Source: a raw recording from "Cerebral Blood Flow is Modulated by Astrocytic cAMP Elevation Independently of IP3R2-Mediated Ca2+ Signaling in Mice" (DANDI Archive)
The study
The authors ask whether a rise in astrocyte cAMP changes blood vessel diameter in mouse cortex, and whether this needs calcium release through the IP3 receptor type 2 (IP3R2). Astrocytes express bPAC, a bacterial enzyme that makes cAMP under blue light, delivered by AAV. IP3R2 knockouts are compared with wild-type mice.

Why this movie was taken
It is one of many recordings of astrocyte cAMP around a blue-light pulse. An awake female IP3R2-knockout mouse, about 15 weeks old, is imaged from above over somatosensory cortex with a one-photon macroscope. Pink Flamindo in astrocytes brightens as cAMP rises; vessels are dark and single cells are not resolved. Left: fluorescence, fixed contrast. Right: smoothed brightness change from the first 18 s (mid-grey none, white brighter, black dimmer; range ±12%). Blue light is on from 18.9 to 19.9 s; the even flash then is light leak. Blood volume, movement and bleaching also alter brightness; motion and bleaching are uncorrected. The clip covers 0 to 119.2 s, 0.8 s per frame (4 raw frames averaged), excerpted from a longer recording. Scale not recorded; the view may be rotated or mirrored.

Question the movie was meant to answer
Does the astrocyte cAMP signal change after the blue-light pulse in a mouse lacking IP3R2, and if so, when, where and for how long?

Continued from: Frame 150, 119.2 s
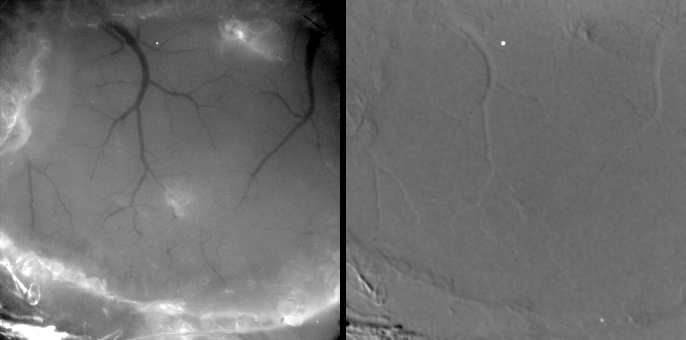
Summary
Astrocytes set cAMP by balancing cyclase synthesis against phosphodiesterase breakdown. bPAC adds a light-driven cyclase that needs neither a receptor nor, in principle, IP3R2 calcium release. Before the pulse, Pink Flamindo stayed within about 1% of baseline, with small swings shared with the pial vessels. The step at 19.2 s is mainly light leak, and so is the extra brightness at 20.0 s, which has the leak's spatial pattern. By 20.8 s the signal was already about 7% above baseline and it held 7 to 8% until about 37 s, without an early decay or further build-up. It then fell fairly steadily, with swings, to half height near 58 s and to baseline near 86 s, ending about 2% below it. This is consistent with cAMP made quickly by bPAC, sustained while the enzyme relaxed and then cleared by phosphodiesterases. The pial vessels repeatedly gained and lost haemoglobin contrast. Absorption along the larger tree ran somewhat above rest from about 24 to 60 s, interrupted at 44 to 45 and 53 s, but part of this may be lumens gaining less signal than astrocytes. Apparent trunk width stayed within about 5%. Brief brain displacements at 20, 68, 86 and 99 s disturbed the signal.

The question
Yes for the signal, with limits on its cause. Pink Flamindo rises after the pulse in this IP3R2 knockout. The rise is complete by 20.8 s, the first frame clearly free of leak, is broad across the window, and is strongest around the inner patch and toward the bright lower margin. It holds for about 17 s, then declines for about 50 s. The territory of the larger tree returns to baseline first, near 77 s, and the tissue toward the second tree last, near 88 s. Light leak hides the true onset, while blood, movement and bleaching blur the end; if the final deficit is bleaching, the cAMP tail lasts somewhat longer. Persistent photoswitching is unlikely: photoactivation of the mApple-based R-GECO1 relaxes with a half-life under 1 s [PMC3586699], and Pink Flamindo alone rose little under blue light in cultured cells [PMC5544736]. No bPAC-free control was seen here. Another recording from this mouse, two other knockouts and two wild-type mice showed rises of about 6 to 9% and similar times to half height. That suggests no large dependence on IP3R2, but so few animals cannot exclude a modest one.

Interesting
1. The signal reaches its level within a second of the pulse, stays flat for about 17 s, then falls almost linearly. Either synthesis by slowly relaxing bPAC balances breakdown, or cAMP exceeds the sensor's range until it has dropped enough; moderate confidence in the time course, low in the cause. Vary pulse length and intensity: saturation would lengthen the plateau without raising it. Compare mice with Pink Flamindo but no bPAC, and a cAMP-insensitive sensor mutant.

2. Pial vessels pale abruptly at about 45, 68, 86 and 99 s, each time as the brain shifts, but also at 53.6 s without a sideways shift. No regular rhythm was found, so movement and arousal may drive most events, with occasional vasomotion; low to moderate confidence. Record vessel diameter, haemoglobin reflectance, pupil and locomotion over longer periods, with and without blue light.

3. The last elevation lingers between the inner patch and the second tree. Higher bPAC expression, more light or slower phosphodiesterase clearance there could explain it; low confidence, since local blood also matters. Map bPAC and sensor expression histologically, then repeat with graded light and a phosphodiesterase inhibitor, correcting for haemoglobin.

